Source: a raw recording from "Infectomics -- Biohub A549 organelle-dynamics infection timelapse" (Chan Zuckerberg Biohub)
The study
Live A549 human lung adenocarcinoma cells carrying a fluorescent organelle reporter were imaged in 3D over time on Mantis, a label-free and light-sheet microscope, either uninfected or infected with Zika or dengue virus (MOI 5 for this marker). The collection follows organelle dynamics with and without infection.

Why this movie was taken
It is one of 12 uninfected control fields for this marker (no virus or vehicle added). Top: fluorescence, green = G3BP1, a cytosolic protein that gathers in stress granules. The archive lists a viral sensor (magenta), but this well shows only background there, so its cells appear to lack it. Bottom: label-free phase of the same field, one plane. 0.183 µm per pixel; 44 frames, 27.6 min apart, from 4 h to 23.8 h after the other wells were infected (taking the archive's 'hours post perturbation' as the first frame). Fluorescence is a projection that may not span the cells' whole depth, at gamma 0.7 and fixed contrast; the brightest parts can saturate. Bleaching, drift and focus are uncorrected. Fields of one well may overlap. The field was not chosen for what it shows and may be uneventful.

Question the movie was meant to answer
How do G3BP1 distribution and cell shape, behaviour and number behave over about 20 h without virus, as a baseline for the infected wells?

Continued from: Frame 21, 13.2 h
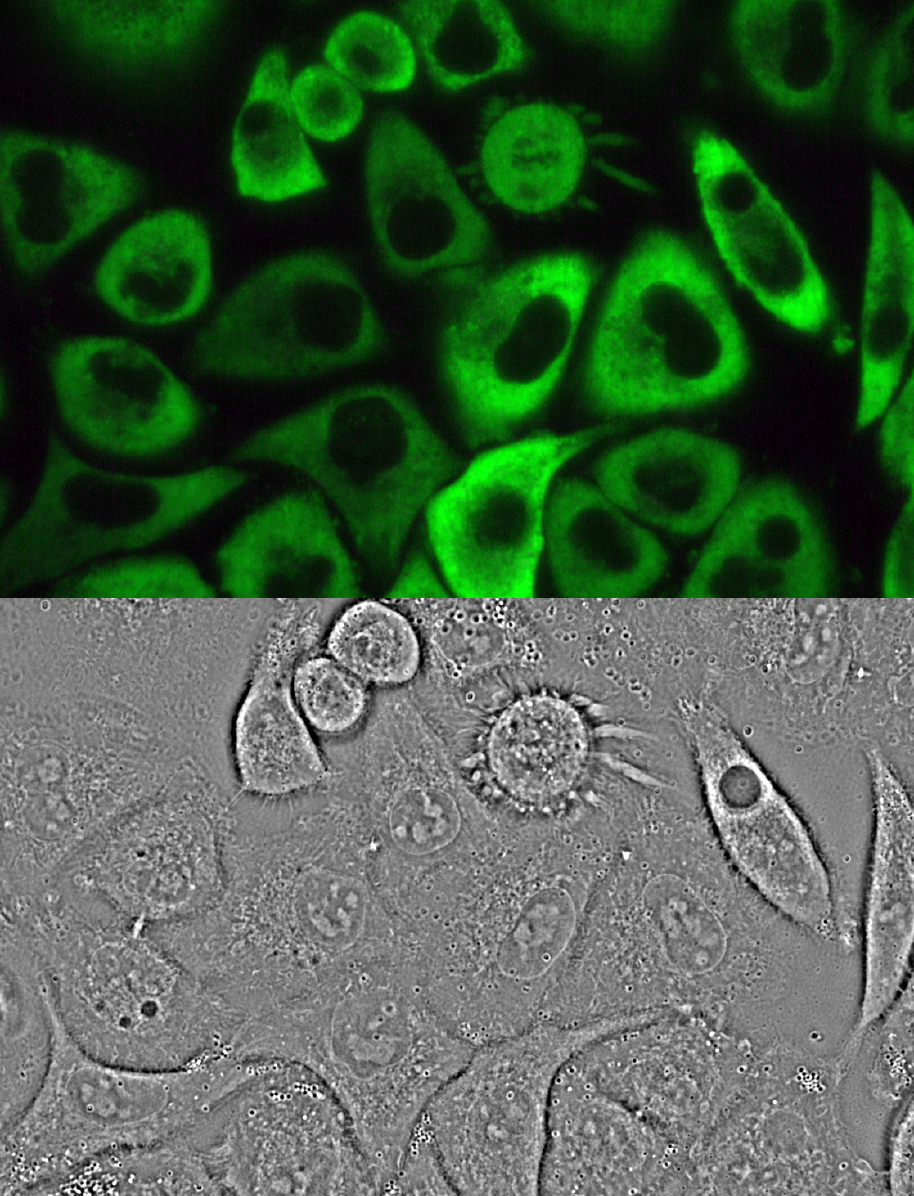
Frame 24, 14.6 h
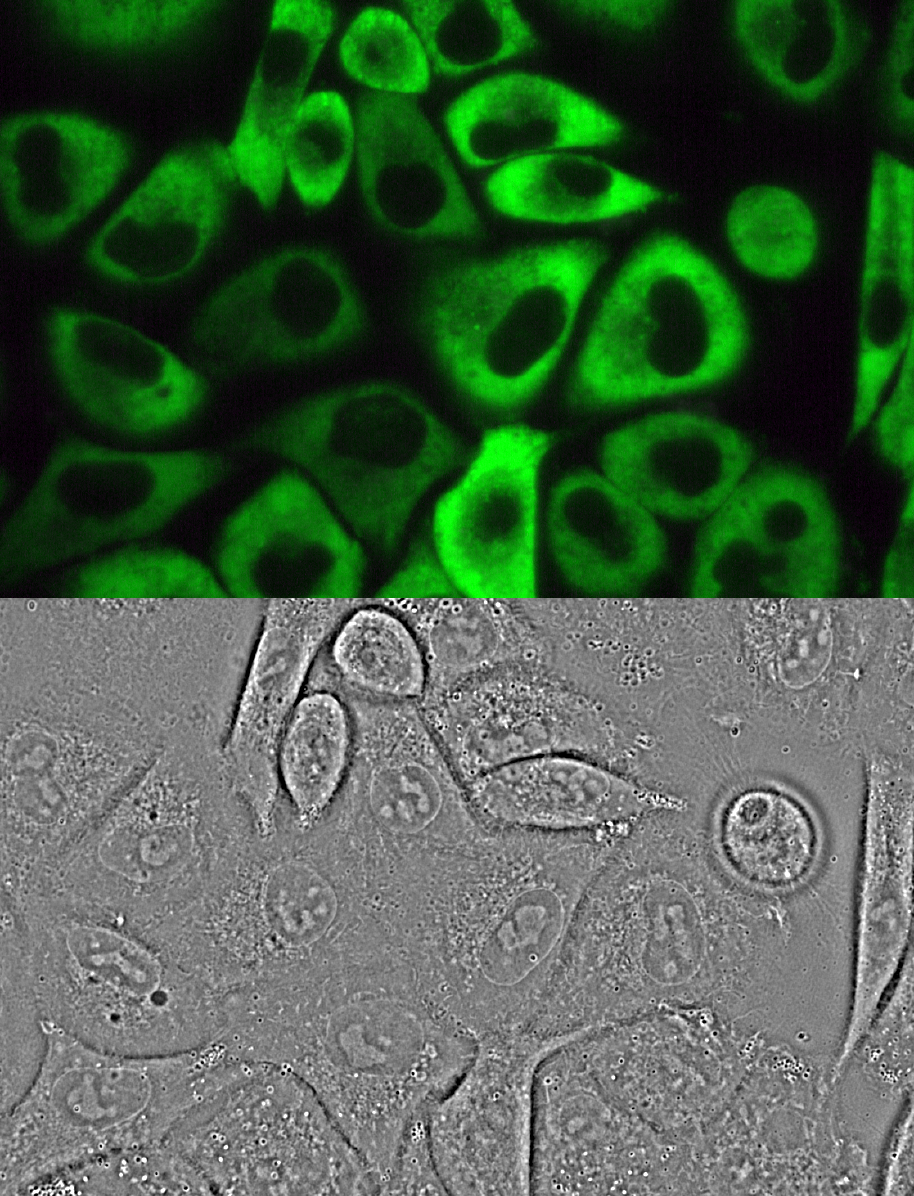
The upper bright cell finishes division within one interval: by 13.7 h its two daughters are already flat, with nuclei clearing of G3BP1. Both brighten as they spread and their nuclei sharpen. This supports rounding and mixing with the nuclear space, rather than protein loss, as the cause of the mother's dimming.

The formerly blebbing cell keeps its spindle shape, nucleus and vacuole through 14.1 h, then by 14.6 h is a smooth sphere with G3BP1 throughout and faint darker streaks inside. It is probably in mitosis, with the envelope gone. Rounding from detachment or early death remains possible, but nothing shows fragmentation. A round compartment, probably the vacuole, persists in phase without a matching G3BP1 void, so it may lie outside the fluorescence depth.

One of the earlier bright pair elongates about three hours after separation, while its sister is still a rounded, refractile cell, so respreading speed varies both between pairs and within one. Perinuclear specks remain few, with no stress granules.

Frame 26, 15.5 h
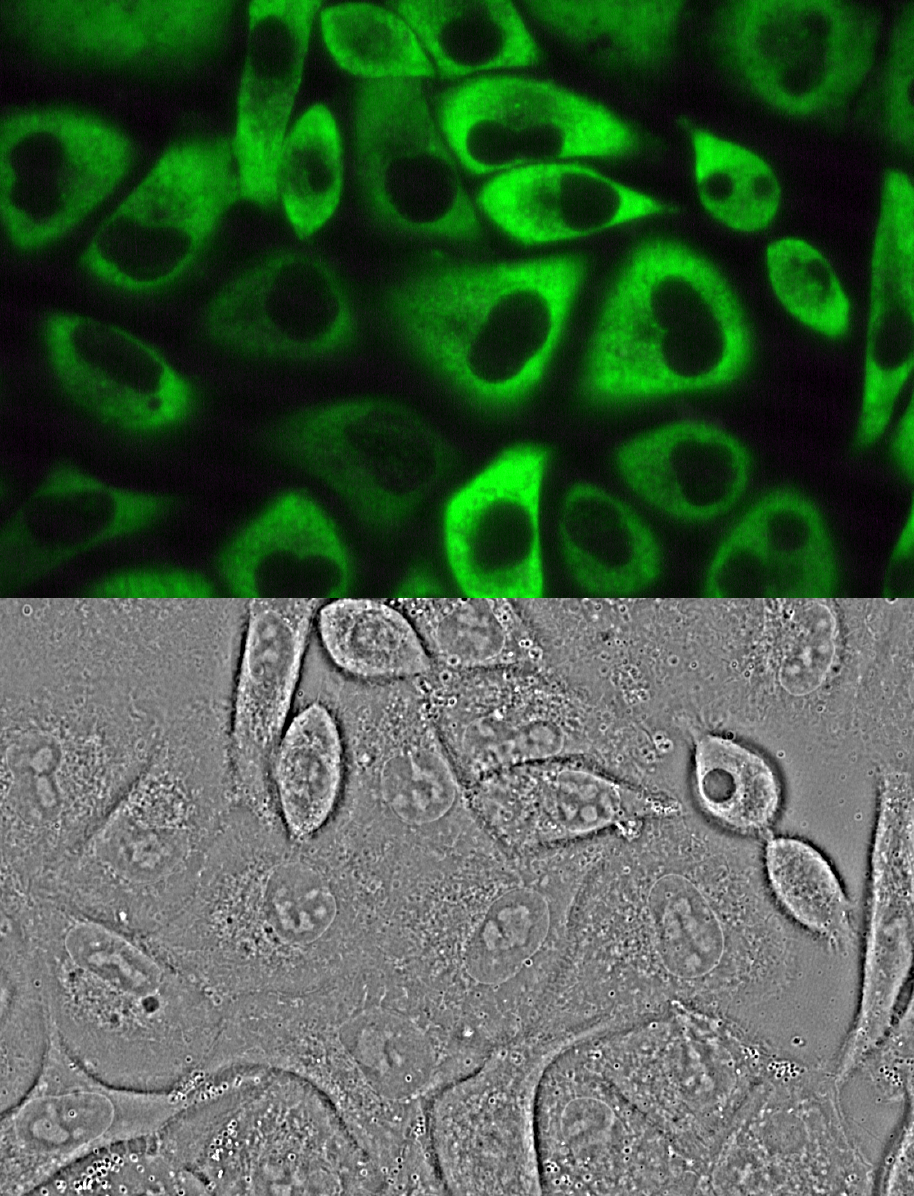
The formerly blebbing cell has divided, confirming that its rounding was mitotic and ruling out early death. It is still a sphere with G3BP1 throughout at 15.1 h; by 15.5 h two tapered daughters meet at a narrow point, probably the intercellular bridge. Its earlier blebbing is also unlikely to have been respreading after a division, since that would imply a cell cycle of roughly 11 h, short for A549, whose doubling time was about 24 h in one study [PMC7781920].

The upper daughter has two round G3BP1-free spaces. One coincides with the sharp vacuole in phase, so the other is probably its re-forming nucleus. The vacuole therefore survived mitosis and went to one daughter, and its void now shows in fluorescence, consistent with it having lain outside the imaged depth in the sphere. The sister has a fainter, irregular void, probably a nucleus still rebuilding.

The slow-spreading bright pair are now both tapered, but they remain compact and refractile, so they have not flattened like other daughters. Several flat cells look dimmer with blurred nuclei, probably a focus shift rather than G3BP1 loss, and no stress granules appear.

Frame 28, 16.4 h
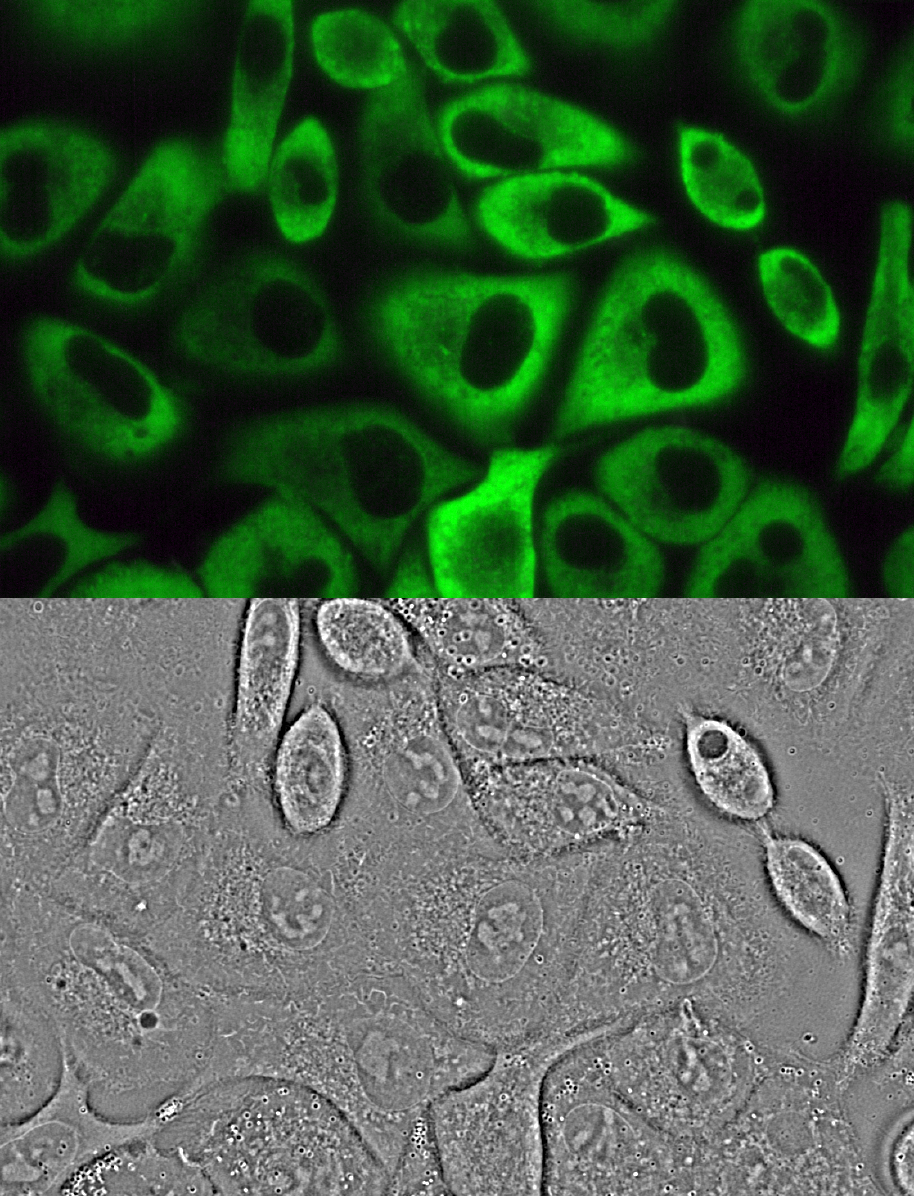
The latest daughters are still joined about an hour after they separated, which fits slow abscission: their narrow point draws into a short, thin strand, probably the intercellular bridge. Both stay compact rather than spreading. The sister's irregular void becomes a large, dim oval, probably its growing nucleus blurred by cytosol above or below. The upper daughter has a similar dim interior between two small round voids that have moved to opposite ends. One void matches the sharp vacuole, so I now doubt that the other is the nucleus; a second vacuole fits better, with the dim centre as the nucleus.

The bright cell at the bottom shows a hazy nuclear void at 16.0 and 16.4 h. The void was also hazy at 15.1 h and crisp at 15.5 h, the frame in which flat neighbours' nuclei blurred, so the change is a shift in imaged depth within a thick cell, with no sign of mitotic entry.

The flat cell beside it shows a sharp nucleus again, supporting a focus shift behind its earlier dimming. The notch-focus cell keeps only tiny specks, and no cell forms stress granules.

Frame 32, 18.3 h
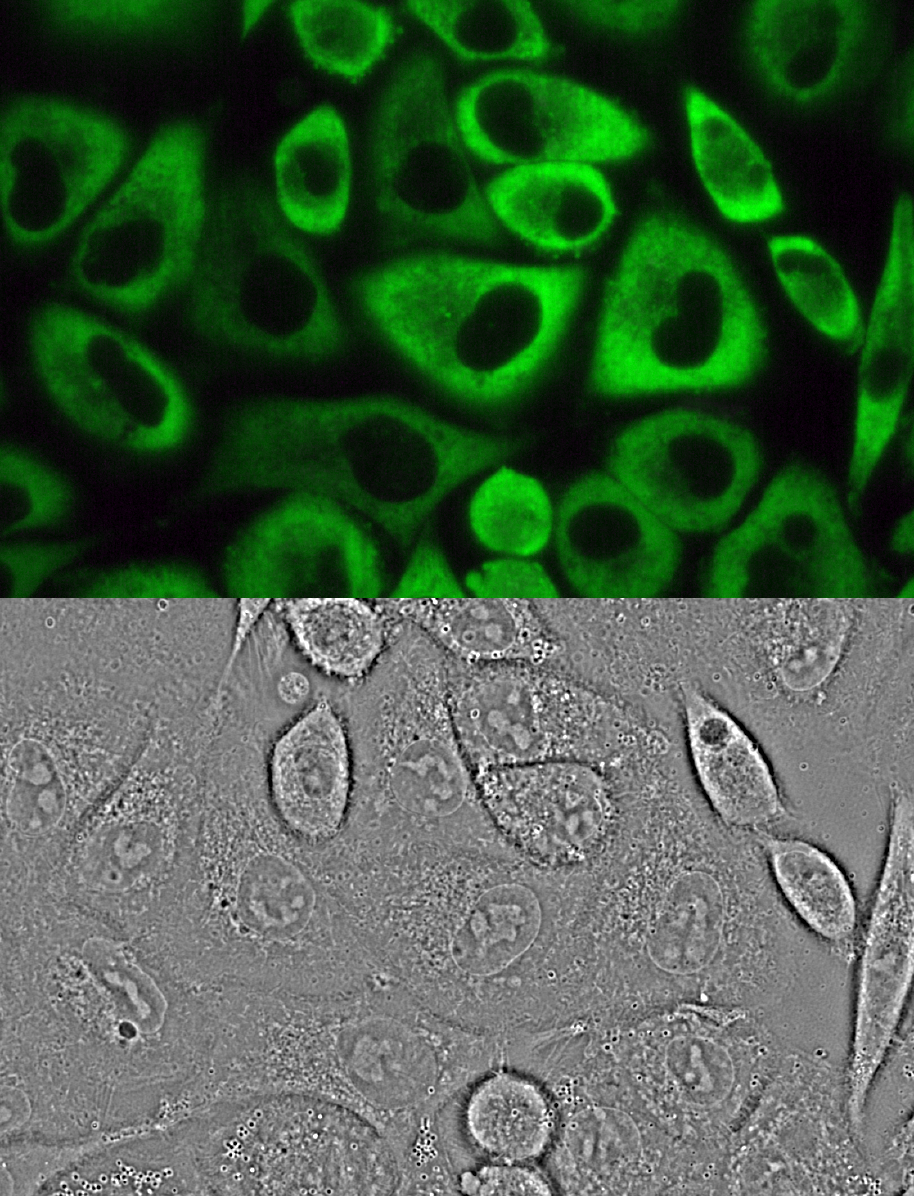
The bright cell at the bottom divides, rounding and splitting within an hour. It is still anchored by its tapered extension at 17.4 h, with a blurred region of lower G3BP1 marking its nucleus. By 17.8 h it has rounded, with G3BP1 throughout around a small dark patch, probably chromosomes, and by 18.3 h there are two rounded daughters, one still blebbing. The nuclear region persists until 17.4 h, so the earlier haziness of its void was not envelope breakdown and gave no warning of division.

The vacuole-bearing daughter blebs all over at 16.9 h and is smooth by 17.4 h, much as its mother did, so transient cortical contraction again proves reversible. The sisters stay close, but their bridge is no longer clear and abscission cannot be timed. One of the slow-spreading bright pair, at the top edge, also becomes rounder and by 18.3 h is blebbing around its margin, seven hours after its birth.

A tailed cell in the upper cluster pulls in its tip by 17.4 h, leaving faint fibres, yet keeps its nucleus: contraction without mitosis. The first division's remaining daughter lifts its lower end and leaves across the top edge. Perinuclear foci remain isolated, and no stress granules form.

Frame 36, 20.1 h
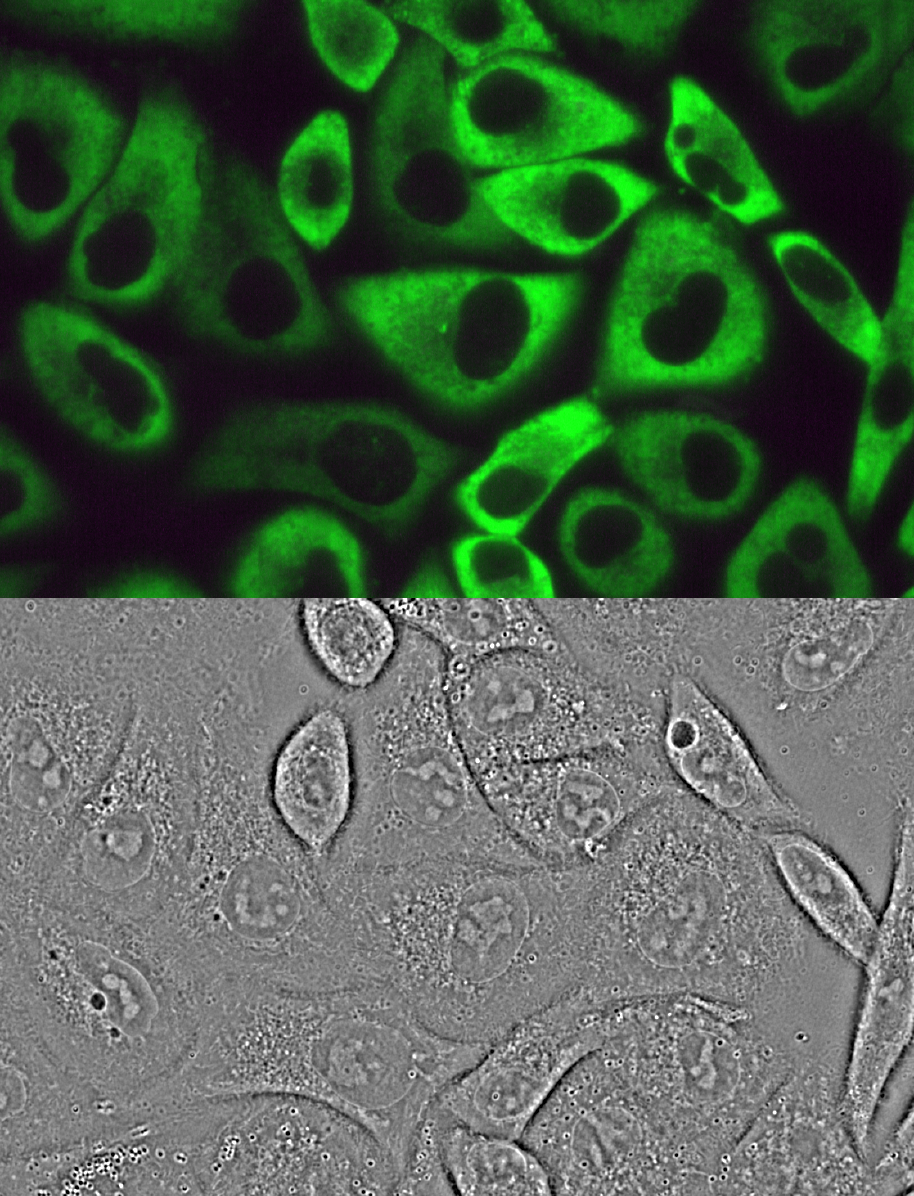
The newest daughters rebuild their interphase organization quickly. At 18.7 h, one frame after they were rounded, both are already spreading with G3BP1-free nuclei. The upper one then extends between its larger neighbours, its nucleus staying near its sister. A pinched contact still joins the pair at 20.1 h, probably around a persisting bridge.

The vacuole-bearing daughter respreads, and its nucleus comes into clear view: by 20.1 h a lobed G3BP1 void matches a nucleus with nucleoli in phase, separate from the vacuole. The void I had called a second vacuole was therefore probably a nuclear lobe.

The tailed cell that retracted in the upper cluster sends out a new pointed protrusion, so its contraction was reversible. At the top edge, the slow-spreading bright daughter is round and blebbing at 18.7 and 19.2 h, with a nuclear void at 18.7 h, then smooth and tapered by 20.1 h. Its void blurs again as it does so, probably because the nucleus leaves the imaged depth; under nine hours after birth, mitosis is unlikely.

The cell left of the notch-focus cell keeps one perinuclear focus, without general granule formation.

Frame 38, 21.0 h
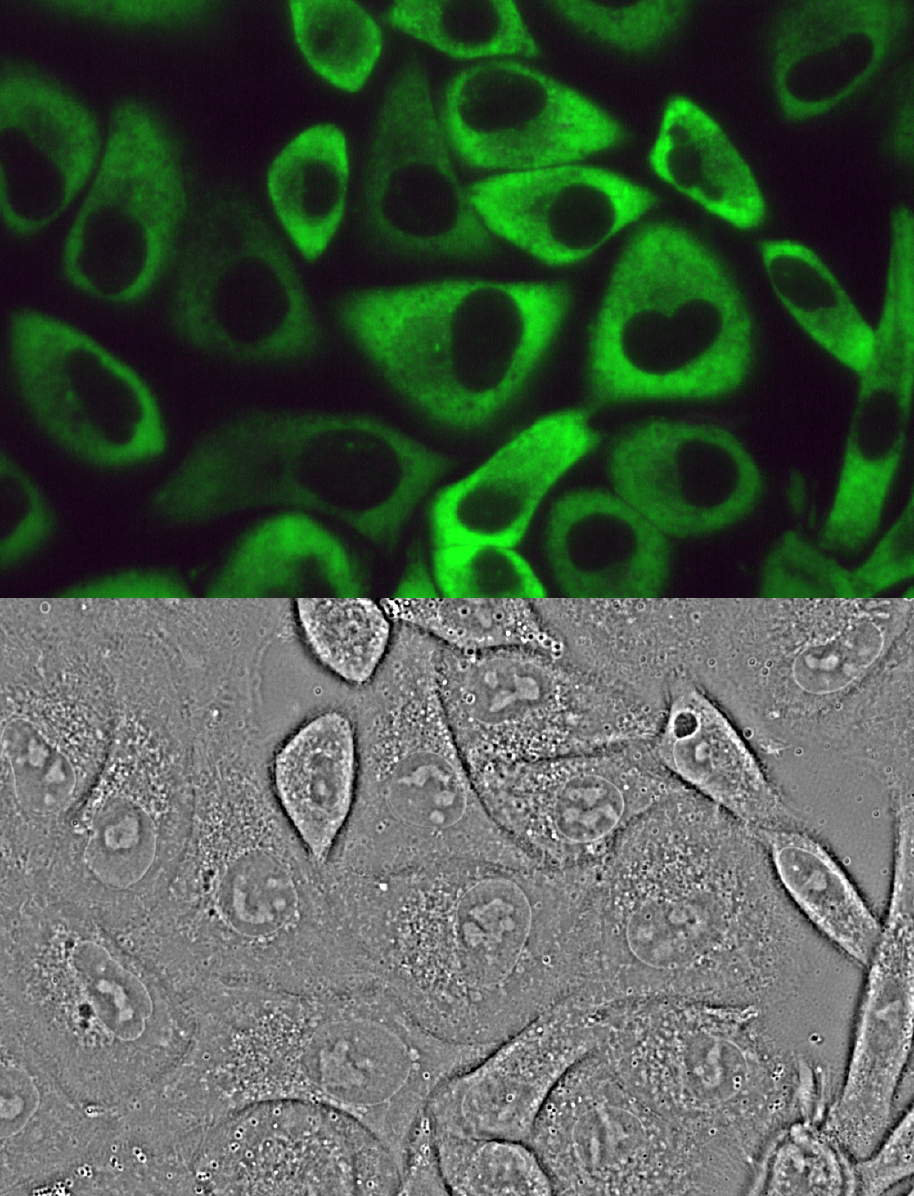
The flat cell in the lower-right corner rounds up within one frame interval, probably entering mitosis. At 20.1 h it has G3BP1-free nuclear lobes; by 20.6 h it is a refractile dome, evenly filled with G3BP1, with cytosol-containing remnants on its retraction fibres. By 21.0 h its outline is rough and its G3BP1 irregular. It could be dividing partly outside the field, but blebbing or early death remains possible.

In the notch-focus cell, the nuclear notch swings by about 40° in this interval, from facing obliquely sideways to facing the cell's narrow end, so the nucleus is probably rotating; in other cells, dynein and microtubules drive such turns. Some reshaping could contribute.

The slow-spreading bright daughter at the top edge keeps a hazy nuclear void and stays tapered rather than rounding, which fits a nucleus outside the imaged depth. The newest sisters now meet along a broader contact, hiding any bridge. The neighbouring cell's single focus persists, without stress granules.

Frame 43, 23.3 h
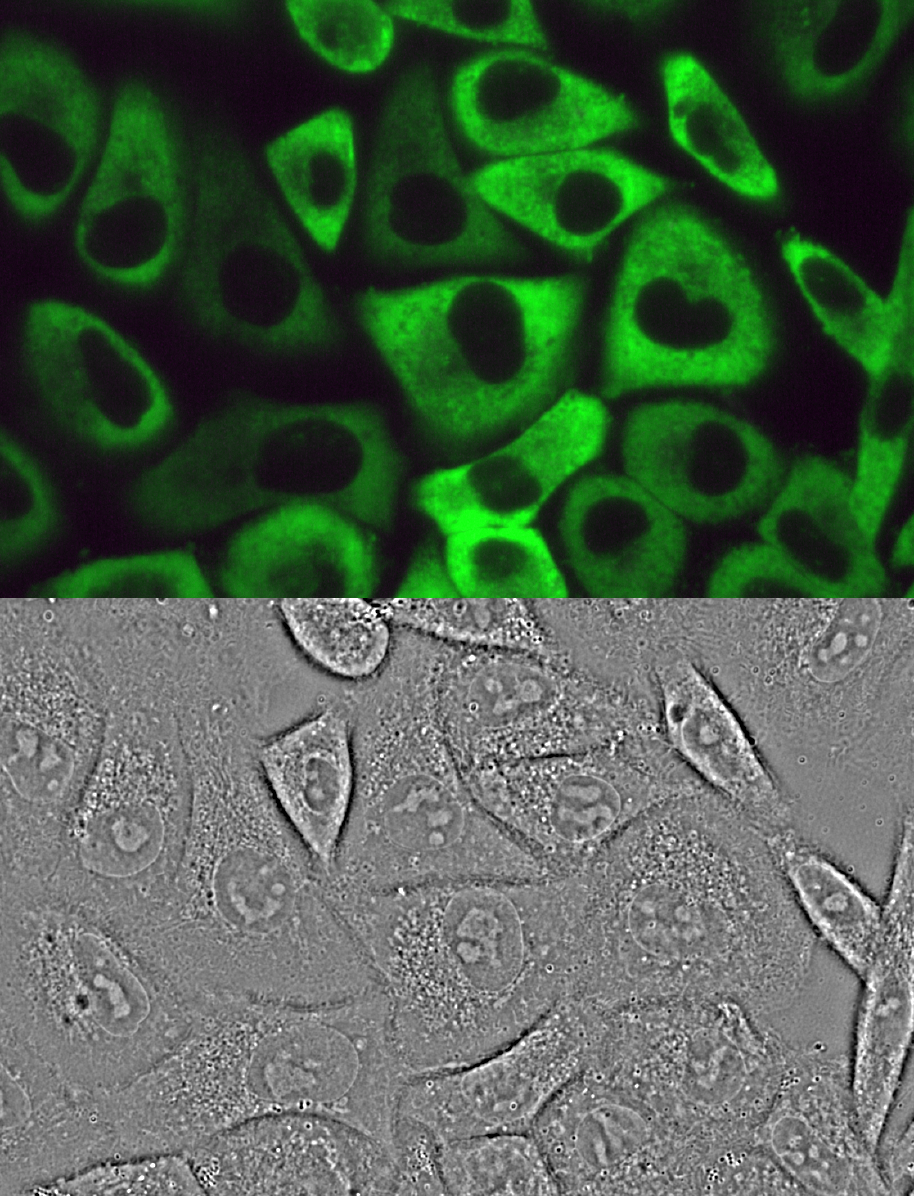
The corner cell that rounded up survives and has probably divided, so early death is unlikely. At 21.5 h a wedge-shaped cell stands in its place with a hazy, irregular nuclear void. By 23.3 h it lies flat, with a clearer void and nucleoli in phase, as expected when a nucleus rebuilds and import restores exclusion of G3BP1. A second cell at the bottom edge is plausibly its sister, but their separation was not seen.

The vacuole-bearing daughter's vacuole shrinks gradually, from about 4 µm at 21.0 h to about 3 µm by 23.3 h in phase, while its G3BP1 void becomes faint or lost from 22.4 h. This could be fluid loss or fusion, although part of it may be leaving the imaged plane. Its sister pulls in its pointed tip by 22.4 h, opening a gap, then pushes a rough, ruffling or blebbing tip back toward it, so any remaining bridge has probably gone.

The notched nucleus now turns only slightly, so its rotation was not sustained. Small-scale G3BP1 graininess produces no stress granules.

